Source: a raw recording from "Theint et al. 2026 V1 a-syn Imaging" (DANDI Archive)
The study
The authors inject primary visual cortex (V1) of Thy1-jRGECO1a mice with alpha-synuclein pre-formed fibrils, which seed aggregates, or a control solution, and image the awake mice through a cranial window over the following months. They ask how cortical alpha-synuclein pathology affects spontaneous and visually evoked neuronal activity.

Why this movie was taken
It is one of many sessions in the collection, not chosen for its content. It shows upper layers of V1 in an awake, head-fixed mouse facing a black screen, 1 month after injection; the file does not say which injection. Two-photon imaging of jRGECO1a, a red calcium indicator that brightens when neurons and their processes fire; it does not report aggregates. Left: fluorescence. Right: rise above baseline (dF/F against each pixel's 30th percentile, black 0%, white +80%), same field; its faint flickering grain is photon noise. 150 frames, 0 to 59.6 s, 0.4 s apart, each averaging 4 raw frames at 10 Hz, so fast events are blurred. Excerpt of a longer recording. Pixels 1.1 µm. Rigidly aligned; motion in depth remains; bleaching uncorrected; orientation may be rotated or mirrored.

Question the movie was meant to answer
Without a patterned visual stimulus, which cells or processes in this field change brightness, when, and how often?

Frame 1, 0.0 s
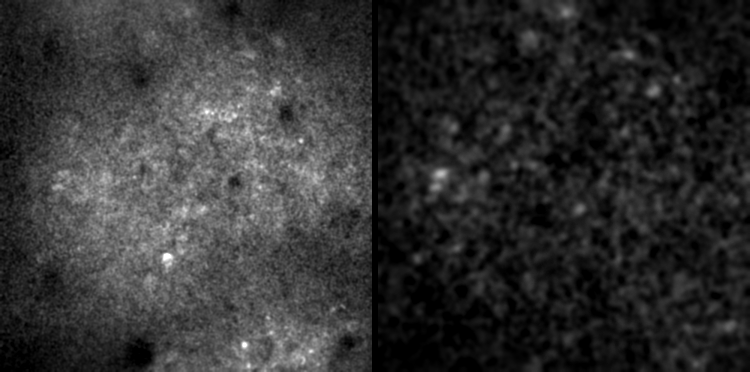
The system is the superficial cortex of primary visual cortex in an awake mouse. Pyramidal neurons, the main cells labelled in Thy1-jRGECO1a lines (PMC6181368), brighten when spikes open voltage-gated calcium channels and calcium binds the indicator. Calcium enters within milliseconds, but in other work the signal takes about 0.1-0.4 s to fall by half (PMC6181368), so each event is a slow shadow of one spike or a short burst. With only a black screen in view, activity should come mainly from recurrent cortical input, thalamic drive and the animal's arousal or movement. The experiment asks whether seeded alpha-synuclein changes that activity, but this animal's injection is unknown, so nothing seen here can be assigned to pathology.

Dendrites and axons too fine to resolve form a diffuse neuropil glow, broken by dark gaps that are probably blood vessels or unlabelled cell bodies. A few compact bright structures, probably somata or thick processes, stand out from it.

Few individual sites are active, most clearly a close pair at one side of the neuropil, which may belong to one cell or two neighbouring processes. The neuropil itself sits about 8% above its baseline, so some weak, distributed activity is probably present. The brightest compact structure shows no clear rise, so its brightness reflects high resting fluorescence rather than current firing. One frame cannot show whether the active sites are rising or decaying.

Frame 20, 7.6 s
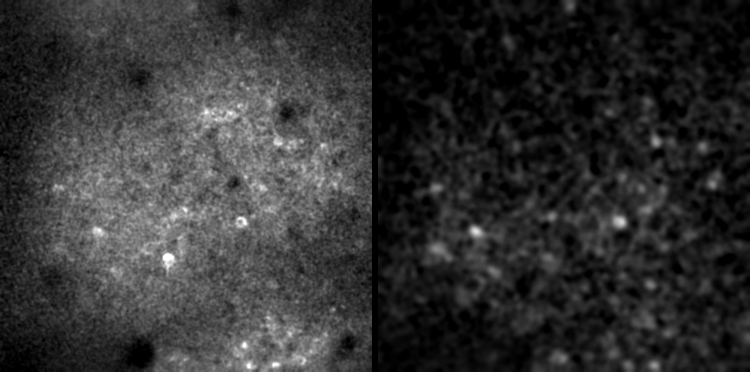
The network alternates between isolated firing and brief field-wide rises. At 0.8 s a compact upper structure fires almost alone in a quiet neuropil and fades by 1.2 s. At 2.8 s the neuropil climbs about 15% above baseline over nearly the whole field, and several scattered cells or processes join between 2.8 and 3.6 s. This suggests shared synaptic drive. By 4.0-4.8 s the neuropil is back at baseline; a second rise to about 13% comes at 7.2 s and is partly spent now.

A small ring-shaped body near the centre, probably a soma whose dark middle is a nucleus that excludes the indicator, shows how one cell takes part. It peaks at 1.2 s, clears by 2.4 s, peaks more weakly at 3.6 s, is near baseline from 4.4 to 6.8 s, and is bright again from 7.2 s. That is probably three separate spikes or short bursts, the first outside either field-wide rise.

A site beyond the central dark gap is strong at 5.2 s while the neuropil is low, so single cells can also fire without shared drive. The pair active at 0.0 s has faded by 0.8 s.

The brightest structure stays steady, which argues against depth motion as the main cause of these rises.

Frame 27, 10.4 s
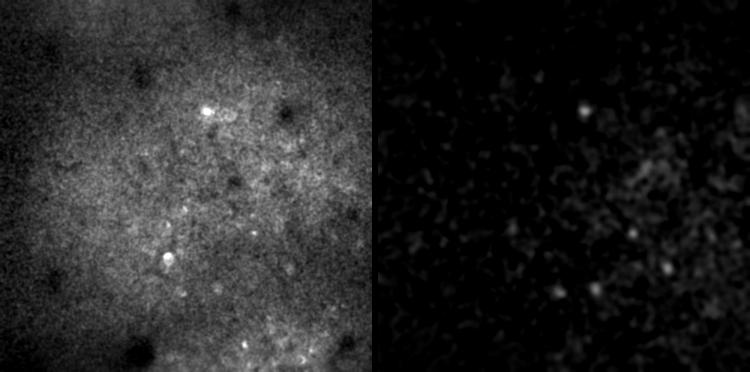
The shared burst that began at 7.2 s reaches its peak, then the network falls quiet. The central ring-shaped soma was still rising at 7.6 s: it peaks at 8.0 s, weakens at 8.4 s and is near baseline by 8.8 s. Other sites join at 8.0-8.4 s, including cells in the lower cluster, and about 20 cells or processes are active together at 8.4-8.8 s. By 8.8 s a neighbouring soma on the opposite side of the brightest structure is among the strongest, and the neuropil around it glows diffusely. It stays strong through 9.2 s, longer than one spike should last, so it probably fired repeatedly. The glow probably sums calcium in many fine dendrites and axons, suggesting shared local input that recruits cells in staggered order.

Most sites have decayed by 9.6 s. At 10.0 s one new site fires alone; by 10.4 s it is fading while the compact upper structure and a few small sites brighten. The neuropil is now widely dimmer, probably from reduced synaptic drive. The brightest structure keeps its contrast, so little of the dimming needs depth motion.

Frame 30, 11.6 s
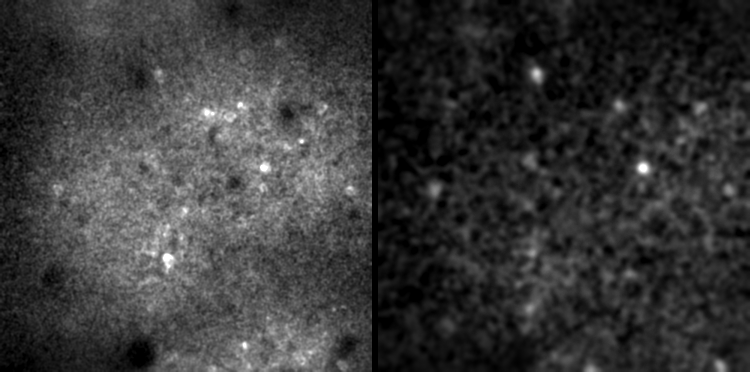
The network climbs out of its brief lull, with one cell or process staying active while others join only briefly. A compact site in the neuropil, at baseline at 10.4 s, is bright by 10.8 s and still strong at 11.2 and 11.6 s. Calcium from a single spike should be falling by then, so this is probably repeated firing that outpaces clearance. Nearby, an elongated patch of neuropil brightens at 10.8 s and fades, perhaps dendrites or axons sharing the same input. Two other sites flash at 11.2 s and are back near baseline by 11.6 s, when a different one beside a dark gap in the upper neuropil peaks after a faint start. The upper-neuropil site from 10.4 s has decayed.

Meanwhile the neuropil recovers across nearly the whole field, suggesting renewed widespread synaptic drive, possibly from arousal. A return in focal depth could produce the same rise, and fine spots appearing around the brightest structure at 11.6 s fit either reading.

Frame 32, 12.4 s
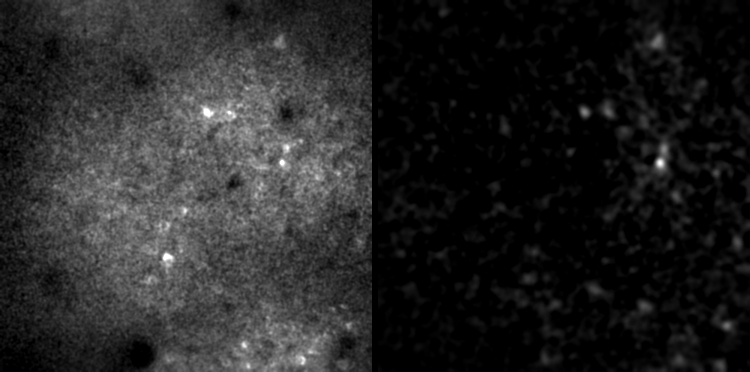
The network drops back toward quiet, and firing passes to different cells or processes. The site that had stayed active since 10.8 s loses most of its signal by 12.0 s and is at baseline by 12.4 s, as expected once repeated firing stops and calcium is cleared. The site beside the upper dark gap also falls to near baseline within 0.4 s. Losses this fast fit the indicator: in other Thy1-jRGECO1a mice the signal falls by half in less than 0.2 s (PMC6181368). A small structure beside the brightest one rises briefly at 12.0 s, then fades.

By 12.4 s a close pair, next to the formerly persistent site but distinct from it, brightens, one member much more than the other. They may be one neuron's soma and process or two neighbours sharing input. An uppermost site and the compact upper structure brighten weakly.

Meanwhile the neuropil dims over most of the field, least around the new pair, so shared synaptic drive is probably falling. The fine spots around the brightest structure fade too, but that structure keeps its contrast, so depth motion is possible without being needed. Arousal cannot be judged, because nothing here records it.

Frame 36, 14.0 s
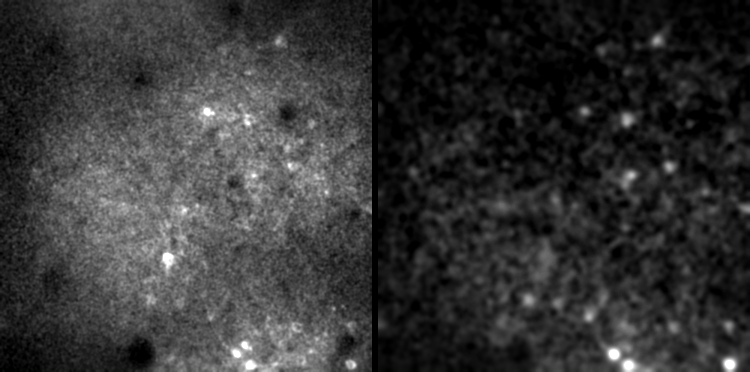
The network goes from one-at-a-time firing to a shared burst. Calcium in the close pair clears by 12.8 s, while a site beside the lower-corner dark gap flashes and then weakens over 0.4 s. A small ring-shaped body, probably a soma, next to a dark gap in the upper neuropil is bright only at 13.2 s, so it probably fired a single spike or short burst. By 13.6 s almost no site is strongly active, though the neuropil of the lower half has begun to glow faintly.

At 14.0 s two neighbours in the lower cluster and a third cell or process near its corner rise steeply together, with weaker sites joining in the central and upper neuropil. The diffuse neuropil signal climbs too, most in the lower and central field. Shared synaptic drive probably built up before recruiting these cells, as in the earlier bursts. Depth motion may add to the broad rise, but it explains less well the large, selective jumps while the brightest structure barely changes.

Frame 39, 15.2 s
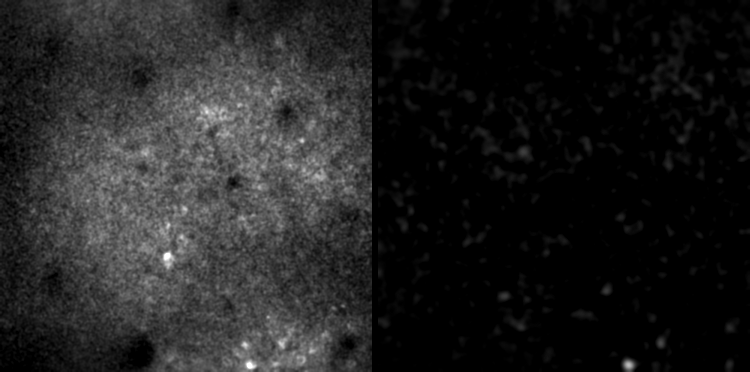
The shared burst breaks up, with cells and processes leaving it at different times. In the lower cluster, one of the two neighbours weakens by 14.4 s, is at about half its peak at 14.8 s and has cleared by 15.2 s. The other stays strong through 14.8 s and still exceeds baseline at 15.2 s, so it probably fired repeatedly or in a longer burst. The process or cell near the corner holds through 14.4 s, halves by 14.8 s and then clears. In the central and upper neuropil, several sites stay active at 14.4 s and one strengthens, showing staggered recruitment, but most are weak by 14.8 s, when a central site rises briefly.

By 15.2 s the neuropil has fallen abruptly, to slightly below its usual baseline, and almost no site is active, which suits withdrawal of shared synaptic drive followed by calcium clearance. The compact upper structure, modestly raised at 14.0-14.4 s, has also returned to baseline. The brightest structure only returns to its usual contrast, so this silence shows no clear sign of a depth shift, though a small one cannot be excluded.

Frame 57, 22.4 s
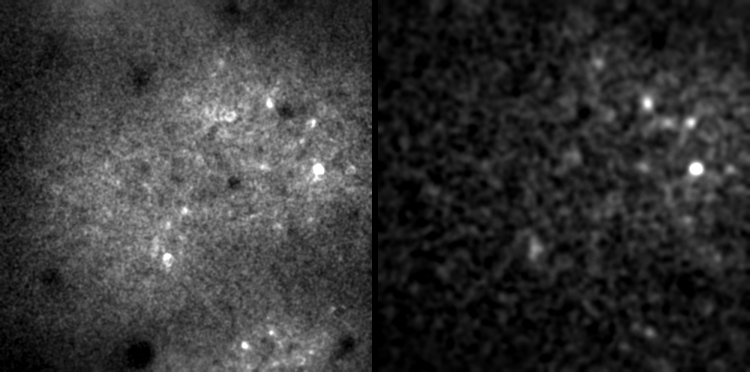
Activity moves from the lower cluster to the central and then the upper neuropil, ending with a stronger, selective group of active cells or processes. The lower-cluster site that outlasted the last burst falls to baseline at 15.6-16.0 s, then fires strongly again at 16.4 and 16.8 s; by 17.6 s its calcium has cleared. A central site peaks at 18.4 s and is still active at 18.8 s, and by 20.0 s the field is almost quiet. At 21.2 s several scattered sites rise, including one beside the brightest structure. By 22.4 s a compact body at the side of the neuropil, at baseline at 21.2 s and faint at 22.0 s, reaches the top of the +80% range. That suggests a burst more than a single spike. Sites around the upper dark gap are active with it, perhaps through shared input.

The neuropil swells at 16.4-16.8, 18.0-19.6 and from 20.8 s on, separated by short lulls at 15.2-16.0, 17.2-17.6 and 20.0-20.4 s. Shared drive therefore waxes and wanes every few seconds, but too few cycles are seen to call it a rhythm. The last swell grows to 10% above baseline by 22.4 s as the selective group fires.

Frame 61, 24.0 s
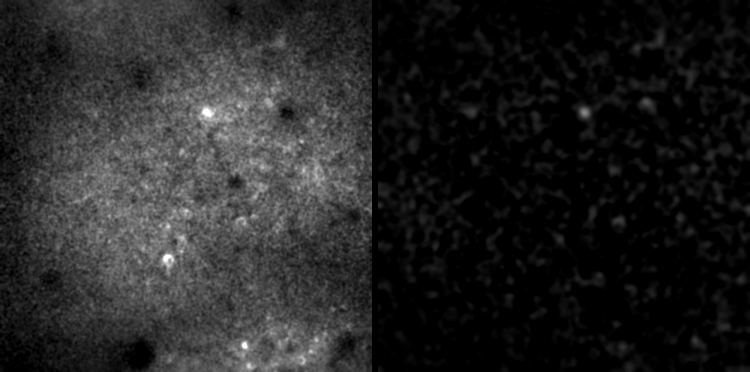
The shared burst peaks, passes to new cells or processes, then collapses. The compact side body stays near the top of the range through 23.2 s, when calcium from one spike should already be falling, which supports the earlier reading of a burst. The site beside the upper dark gap peaks at 22.8 s as the neuropil glows more widely and a few lower-cluster sites join, suggesting shared synaptic drive. By 23.2 s that site has weakened and its neighbour is at baseline, while a site between the central dark gap and the side body, and another below the brightest structure, rise sharply. This looks like staggered recruitment.

By 23.6 s most signals, including the side body's, have dropped steeply; by 24.0 s the field is nearly silent, with the neuropil back at its usual baseline. Withdrawal of drive and calcium clearance can explain this, and the brightest structure keeps its contrast, so no depth shift is evident. The compact upper structure alone brightens at 24.0 s, by about a third, just as its neighbours go quiet. It has done so in earlier lulls, so it may be a cell or process out of step with the shared drive.

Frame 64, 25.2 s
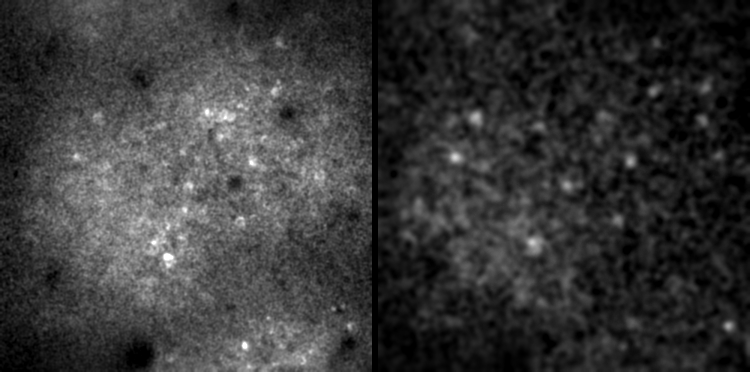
The network comes out of its silence in two steps: a few isolated cells or processes fire first, then the neuropil rises and recruits others. At 24.4 s the neuropil is still quiet while an uppermost site, one beside the lower-corner dark gap and a small ring-shaped body near the central gap, probably a soma, brighten. The uppermost site and the ring-shaped body weaken by 24.8 s, when a site beside the central gap joins, whereas the corner site dips and is bright again at 25.2 s, perhaps from a second spike or burst.

By 25.2 s several new sites are active, including two in the neuropil at the side and one beside the brightest structure. The neuropil climbs about 12% above baseline and its glow is strongest around that structure, suggesting local shared synaptic drive rather than a uniform rise.

The compact upper structure stays modestly raised at 24.4 s and fades over 24.8-25.2 s, the fast rise and slower fall expected of calcium in one cell or process. Depth motion may still alter which fine specks are seen, but an uneven neuropil rise is harder to explain that way.

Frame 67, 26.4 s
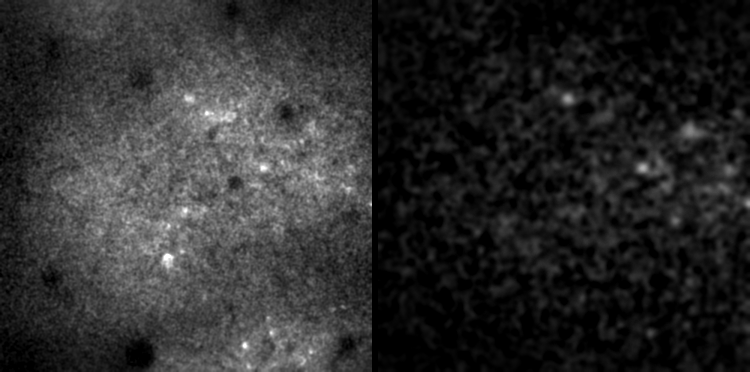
The shared drive peaks beside the brightest structure, then local activity collapses as a weaker, separate group becomes active across the field. At 25.6 s the site beside that structure brightens further and two neighbours roughly in line with it rise sharply. Those two also fired in the burst at 8.4-9.2 s, but peaked at different times then, so they are probably separate cells sharing input rather than parts of one process. By 26.0 s all three have fallen steeply; the outermost keeps the clearest signal, in what looks like a small ring-shaped soma. By 26.4 s they are at baseline, as expected when firing stops and calcium is cleared.

A site toward the lower corner is active at 25.6 and 26.0 s and then fades. By 26.4 s an upper site, another beyond the central gap and a broader patch below the upper gap are active. The neuropil falls almost everywhere but less on that side, so local drive has probably shifted there. The brightest structure keeps its contrast, so the dimming does not need depth motion, though the fading of some fine specks leaves it possible.

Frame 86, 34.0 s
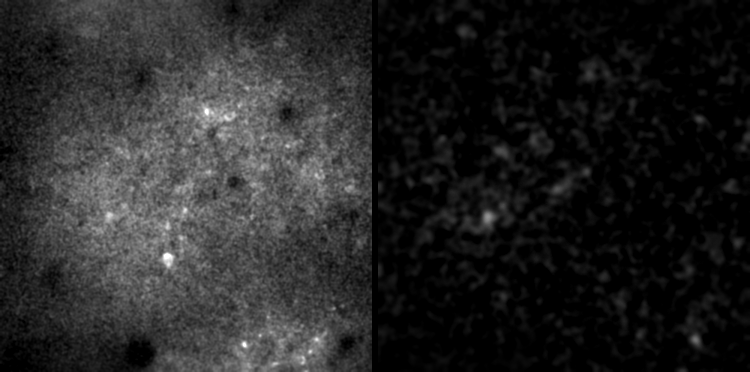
The network produces a few strong, selective events, then alternates between scattered shared activity and quiet. At 26.8 s the body beyond the central gap reaches the top of the range with a close neighbour, on a modest neuropil rise. At 27.2 s the neuropil has fallen, yet the compact upper structure fires to a similar height along with a site nearer the lower cluster; both have roughly halved by 27.6 s.

At 27.6-28.8 s the lower cluster has several active sites, a short row of spots beside the upper neuropil may be one process, and the neuropil swells to about 10% above baseline at 28.4 s, suggesting distributed drive. By 30.4 s fewer sites remain, including one between the brightest structure and the central gap, and a roundish patch beside that structure that could be a soma or local neuropil.

Nearly everything is silent at 31.6 s, with no clear sign of a depth shift in the brightest structure. At 32.8 s a compact body beside the upper dark gap jumps within 0.4 s past the +80% range, probably from a burst, with a side body and weaker distant sites active too. It halves by 33.2 s as calcium clears, and by 34.0 s two other sites brighten modestly.

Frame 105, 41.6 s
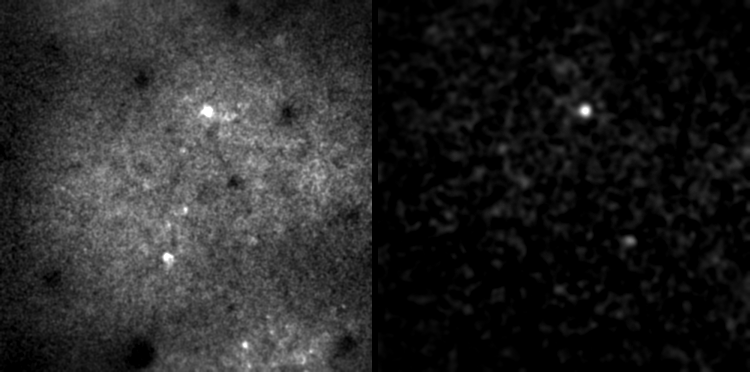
The network stays mostly quiet, with the neuropil rarely more than 6% above baseline, and strong signals come one after another from different single cells or processes. A site beyond the central gap reaches nearly the top of the range at 35.6 s, is still active at 36.0 s and has cleared by 36.8 s. An elongated patch between the compact upper structure and the upper dark gap, probably a process or a few neighbours, peaks at 36.0 s and is fading by 36.4 s.

At 38.0-38.4 s a cell or process at the opposite side of the neuropil is active and is gone by 38.8 s, when the compact upper structure fires almost alone. At 39.2 s that has cleared and a compact body beside the central gap rises steeply; it halves by 39.6 s and fires again weakly at 40.8 s. A lower-cluster site is active at 40.0 s.

At 41.6 s the compact upper structure reaches about the top of the range again, with one weaker site below the central gap. Its steep rises and quick falls while the brightest structure is steady suggest real firing, and they come without much neuropil glow, so this cell or process seems little driven by the shared input.

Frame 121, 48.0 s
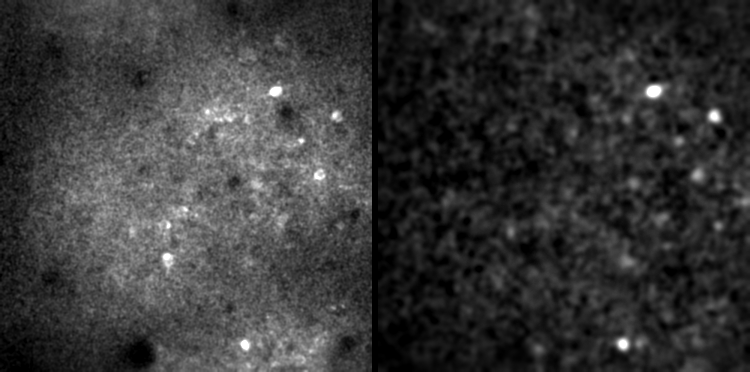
The network gives a scattered burst, sinks into its deepest quiet yet, then re-ignites around the upper dark gap. As the compact upper structure's calcium clears, a central-neuropil site fires at 42.4 s and one at the edge of the lower cluster reaches the top of the range at 42.8 s, when another beside the brightest structure joins a curved patch, perhaps a process. At 43.6-44.0 s several dispersed cells or processes are active.

From 44.4 to 46.4 s the neuropil lies below its usual baseline, by up to 9%. A different lower-cluster site nevertheless fires at 45.6 s and fades at 46.0 s, almost alone. It is weakly active again at 46.8 s and strong at 48.0 s, probably from a second burst. By then a body beside the upper dark gap, rising since 47.6 s, exceeds the range, two side sites are active (one ring-shaped, probably a soma), and the neuropil rises broadly, suggesting renewed shared input.

The brightest structure loses up to a third of its contrast between 44.8 and 47.6 s, so depth motion probably deepens this silence. It coincides with the lone firing too, but the site comes and goes within it and is just as bright at 48.0 s with contrast restored, which favours real activity.

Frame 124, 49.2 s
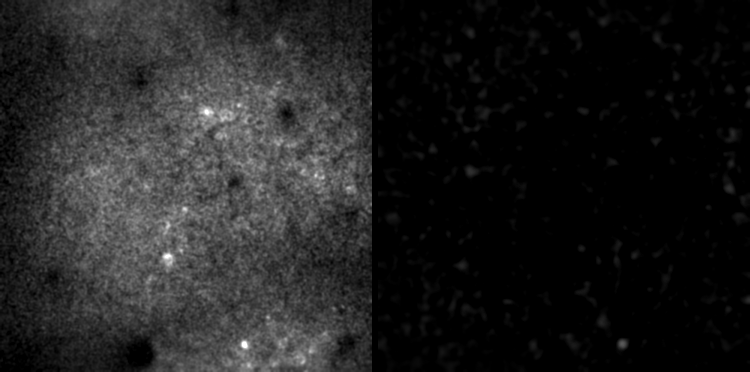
The re-ignited burst decays within about a second, passes briefly to new cells or processes, and ends in near silence. The body beside the upper dark gap falls stepwise at 48.4 and 48.8 s as calcium is cleared. The two side sites fade too, the non-ring one faster. By 48.8 s a close pair between the compact upper structure and the central gap is modestly active, along with a stronger site at the side edge. The pair may be two neighbours or parts of one process.

The lower-cluster site behaves differently: it weakens at 48.4 s, brightens strongly again at 48.8 s and is almost the only site still faintly above baseline at 49.2 s. The second rise probably reflects repeated firing, and the faint signal that remains is its calcium clearing while the surrounding neuropil dims.

Waning shared drive probably explains much of the abrupt field-wide drop at 49.2 s, since the brightest structure keeps its usual contrast. The compact upper structure stands out again then with hardly any rise above its own baseline, so a small depth shift may add to the silence.

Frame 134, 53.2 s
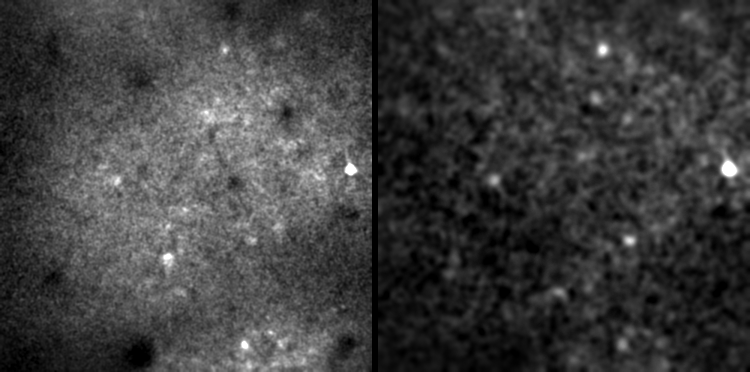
The network passes through weak, scattered activity, falls quiet again, then produces its strongest single-cell event so far as the neuropil rises. The lower-cluster site from 49.2 s is at baseline by 50.0 s. A small site beside the brightest structure is weakly active at 50.0 and 50.4 s, joined at 50.4 s by an upper site. Both have faded by 51.2 s, when the compact upper structure begins to rise; it peaks at 51.6 s, again in a low neuropil. At 52.0 s several lower-cluster cells or processes are active together under a slight neuropil glow, but nearly all are at baseline by 52.4 s. At 52.8 s a body between the compact upper structure and the upper dark gap fires nearly alone.

By 53.2 s a body at the side edge exceeds the +80% range, probably from a burst. A thin extension brightens with it, so this is probably a soma or thick dendrite with calcium also raised in a neurite. An uppermost site is strong and several weaker ones are active too. The neuropil rises about 14% above baseline over the whole field, one of its two largest rises, suggesting shared input. The brightest structure barely changes, so depth motion is not needed to explain this.

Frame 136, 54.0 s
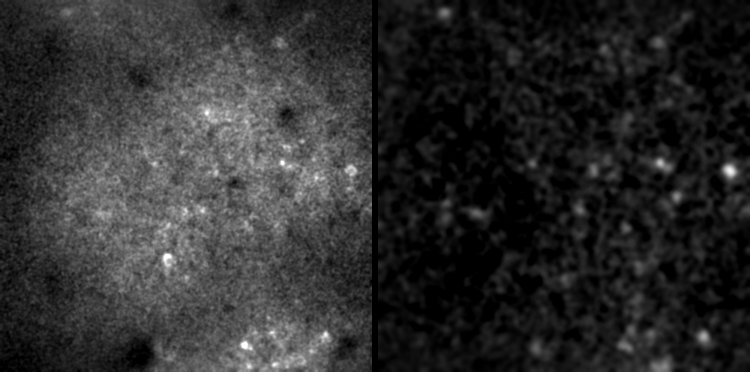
The strongest cell's burst winds down as the neuropil loses its drive and weaker activity passes to other sites. The side body stays above the +80% range through 53.6 s, then falls steeply but is still above baseline at 54.0 s, so it probably fired a burst whose calcium is now being cleared. It now appears as a ring with a dark middle, probably a nucleus excluding the indicator, which favours a soma over the thick dendrite I also considered. Its thin extension is already lost at 53.6 s, perhaps because calcium clears faster from a thin neurite.

The uppermost site weakens by 53.6 s and is near baseline by 54.0 s. A lower-cluster site rises sharply at 53.6 s and has mostly decayed by 54.0 s, when a close pair inward of the side soma and a site beside the lower-corner gap brighten modestly.

The neuropil dims in both steps, from about 14% to 5% above baseline, as expected when shared drive wanes. The brightest structure becomes ring-like but keeps most of its contrast, so depth motion may contribute only slightly.

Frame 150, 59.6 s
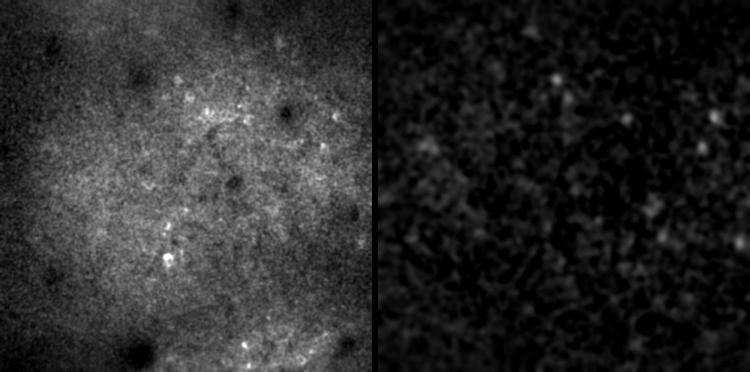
The network gives one more dispersed burst, sinks into a second deep quiet, then re-ignites in different cells. At 54.4 s about a dozen sites fire under a raised neuropil; by 54.8 s the side soma's calcium has cleared, while a body between the compact upper structure and the upper dark gap and a site across the neuropil are strongly active. From 55.2 to 56.8 s the neuropil is below baseline, as low as at 44.8 s. The same lower-cluster site that fired in that earlier silence fires nearly alone at 56.4 and 56.8 s. The brightest structure again loses about a third of its contrast then, so depth motion or the movement behind it accompanies both lone events, although this site fires in steady frames too.

At 57.6 s the compact upper structure rises steeply with another compact site across the neuropil, and both have decayed by 58.8 s. A site below the brightest structure and another beyond the central gap are active at 57.6 s, dip, and rise again at 58.8 s, probably two spikes or short bursts each, as the neuropil glow broadens. By 59.6 s only modest sites remain.

Overall, activity is sparse and changes membership, with intermittent, partly shared drive; pathology cannot be inferred.

